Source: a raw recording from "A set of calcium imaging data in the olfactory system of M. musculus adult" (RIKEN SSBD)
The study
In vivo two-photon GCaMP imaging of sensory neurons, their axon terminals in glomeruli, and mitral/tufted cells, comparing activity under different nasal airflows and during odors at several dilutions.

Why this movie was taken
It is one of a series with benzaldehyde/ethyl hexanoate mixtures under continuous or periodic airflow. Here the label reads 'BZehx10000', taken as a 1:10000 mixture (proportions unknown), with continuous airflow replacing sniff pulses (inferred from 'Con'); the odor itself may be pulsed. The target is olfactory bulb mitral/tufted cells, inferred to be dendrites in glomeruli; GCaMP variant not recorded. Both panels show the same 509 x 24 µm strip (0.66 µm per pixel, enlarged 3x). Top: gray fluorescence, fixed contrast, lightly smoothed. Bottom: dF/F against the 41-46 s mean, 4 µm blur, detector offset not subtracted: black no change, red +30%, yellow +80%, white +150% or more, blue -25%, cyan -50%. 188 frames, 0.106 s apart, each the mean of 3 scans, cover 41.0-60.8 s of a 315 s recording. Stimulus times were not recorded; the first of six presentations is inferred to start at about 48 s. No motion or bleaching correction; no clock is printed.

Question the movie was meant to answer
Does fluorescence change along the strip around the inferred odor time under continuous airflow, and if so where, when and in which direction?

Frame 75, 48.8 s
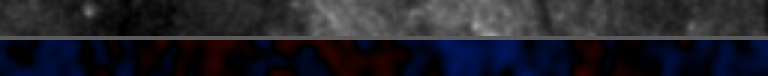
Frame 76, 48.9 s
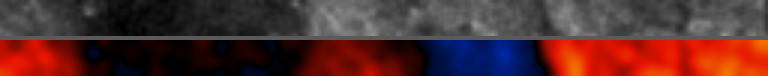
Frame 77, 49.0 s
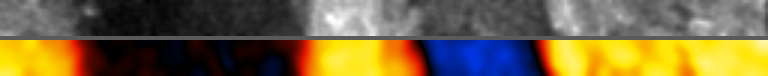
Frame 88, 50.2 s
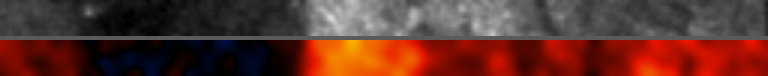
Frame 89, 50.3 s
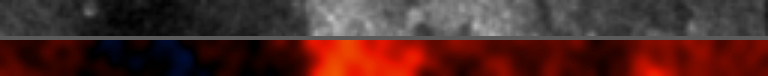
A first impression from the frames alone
Mitral/tufted output pulses twice, about 0.6 s apart, although airflow should be continuous. Excitation jumps at 48.9-49.0 s, peaks near 49.2 and 49.8 s with a partial fall between, and then drains with no third pulse. Steady airflow should remove sniff-locked delivery. The notes report the same pulse pair in a second continuous-airflow recording and a 0.6 s resting rhythm under periodic airflow. The spacing could therefore reflect residual nasal airflow, a pulsed odor valve, or a bulbar rhythm that outlasts the sniff. No 0.6 s rhythm is obvious before the odor, so a rhythm in air alone is unlikely; modulated odor or an odor-evoked circuit rhythm remains. Two peaks cannot establish a rhythm.

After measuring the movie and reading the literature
Paired burst probably follows two odor puffs
Under steady nasal airflow, output neurons of the mouse smell center answered an odor with exactly two bursts about 0.6 s apart in both recordings examined, most likely because the odor arrived as two timed puffs, although the odor delivery itself was never recorded.

The decisive test, an odor or valve trace, does not exist, and five of six presentations are missing from each file. The cause is therefore inferred.

What is seen is solid. In 2 of 2 continuous-airflow movies, four excited zones brighten, partly fade and brighten again 0.58-0.63 s later, while the second tuft darkens at nearly the same two moments. The change far exceeds pre-odor scatter. Motion under one source pixel, repeated frames, lamp flicker and three-scan averaging do not explain it; the dark zone does not pulse and opposite signs coexist.

There are exactly two pulses. The second is 65-82% of the first, but a third is about zero in 8 of 8 excited zones, and artificially added third pulses of 15% are recovered in 6 of 8. That speaks against a rhythm that rings and fades. Two of 2 periodic movies show the same pair, on artificial sniffs 0.598 s apart. In clean air under continuous flow no zone of ten carries that rhythm above null, whereas ten of ten do under periodic flow. The economical reading is two odor puffs timed to imitate two sniffs (about 85%).

Evidence against a simple version must be stated. The spacing differs between zones (0.59-0.67 s in fits) by more than fitting error and is not always 0.598 s; continuous responses begin 0.14-0.18 s later than periodic ones. The two-pulse model barely improves the fit in the suppressed tuft (1.8- and 1.2-fold). A few single zones show nominal slow rhythms in shuffle tests that do not survive comparison with other periods at 0.6 s. Agreement of onset and sniff phase between recordings is only two recordings per condition, and an odor-reset rhythm would give the same onset agreement, so I do not count it against that rival. A weak flow leak modulating one odor step stays possible (about 8%), a nonlinear two-cycle circuit response less so (about 4%).

The first reader named the pulsed valve among its options and said two peaks cannot establish a rhythm; the apparent paradox, pulsing although air is steady, is not supported because odor and air are separate. Hence 'partly supported'.

The nearest opened paper, PMC9145232, shows mitral/tufted cells coupling to valve-pulsed odor; PMC8127944 shows the same for plumes in calcium signals; PMC3027679 found no slow rhythm under continuous clean flow in rats. Nothing is established as new here. The probable source, Iwata et al. 2017, could not be read. One unexplained difference remains: the suppressed tuft recovers between pulses in 2 of 2 continuous movies but in 0 of 2 periodic ones.

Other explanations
Residual 0.6 s nasal-flow modulation acting on one steady odor step lasting about two cycles (about 8%). For: right period, two cycles. Against: no rhythm in air, 0 of 10 zones. Not excluded: a flow change too weak to excite mechanosensation but able to modulate odor.
Odor-evoked circuit rhythm or rebound (about 4%). For: zone-dependent spacing; tuft 2 rebounds to +26% to +34%; onset reset would mimic the clock agreement. Against: no third pulse; a strongly nonlinear two-cycle response is not excluded.
Natural breathing (about 2%). For: post-odor peaks at 1.4-1.5 Hz in single zones of 2 of 2 continuous movies (nominal p <= 0.004, shuffle test that ignores autocorrelation). Against: not shared between zones (mean correlation -0.02 to 0.06), and 0.7 s rather than 0.6 s.
Display, averaging or splice artefact (<1%): see details; opposite signs coexist.

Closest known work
Nearest: PMC9145232 (opened passages): mouse mitral/tufted cells couple to valve-pulsed odor at 2 and 20 Hz. Same: output follows repeated odor pulses. Differs: electrophysiology, breathing anaesthetised mice, known valve timing. Left as new here: nothing established; only the glomerular calcium example with opposite signs under steady flow, with unknown delivery.
PMC8127944 (opened): mitral/tufted GCaMP6f in glomeruli follows odor plumes; awake, wide field.
PMC3027679 (opened): continuous deodorised nasal flow gave no slow rhythm in rats (27 trials, 3 rats); agrees with the absent rhythm here; LFP, clean air.
PMC6597857 (opened): inhalation-linked mitral/tufted GCaMP responses under artificial inhalation, including suppression; 0.25 Hz.
PMC13330860 (opened): sniff-aligned theta in human bulb; relevant to the rhythm rival.
PMC12506969 (opened): secondary account of Iwata et al.

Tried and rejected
Not runnable: alignment of all six presentations, PID or flow trace, sensory-axon control.
Resting rhythm under continuous flow: folding at 0.5985 s, 0 of 10 zones above null, 10 of 10 positive controls; earlier injections of 4-6% stood out in most zones but the left flank needed about 10%. One zone, tuft 2 of movie 17, was nominally positive in the pre-odor shuffle test (p = 0.016), as was tuft 1 (p = 0.024), and left flank (p < 0.002) and R2 of movie 19 (p < 0.002) post-odor; these failed in the folding test against other periods.
Third pulse: none, with injections recovered in 6 of 8 zones.
My earlier argument that clock agreement separates puffs from a rhythm was dropped: an odor-reset rhythm predicts it too.
Motion, duplicates and global brightness rejected. Averaging: each frame averages three scans at about 28 Hz (0.106 s); this blurs but cannot make a six-frame dip of 40-67%. A faster rhythm aliasing to 0.6 s is not directly testable, but it would not be confined to the odor. The 20 s excerpt hides five presentations. PMC6596515 not in collection.

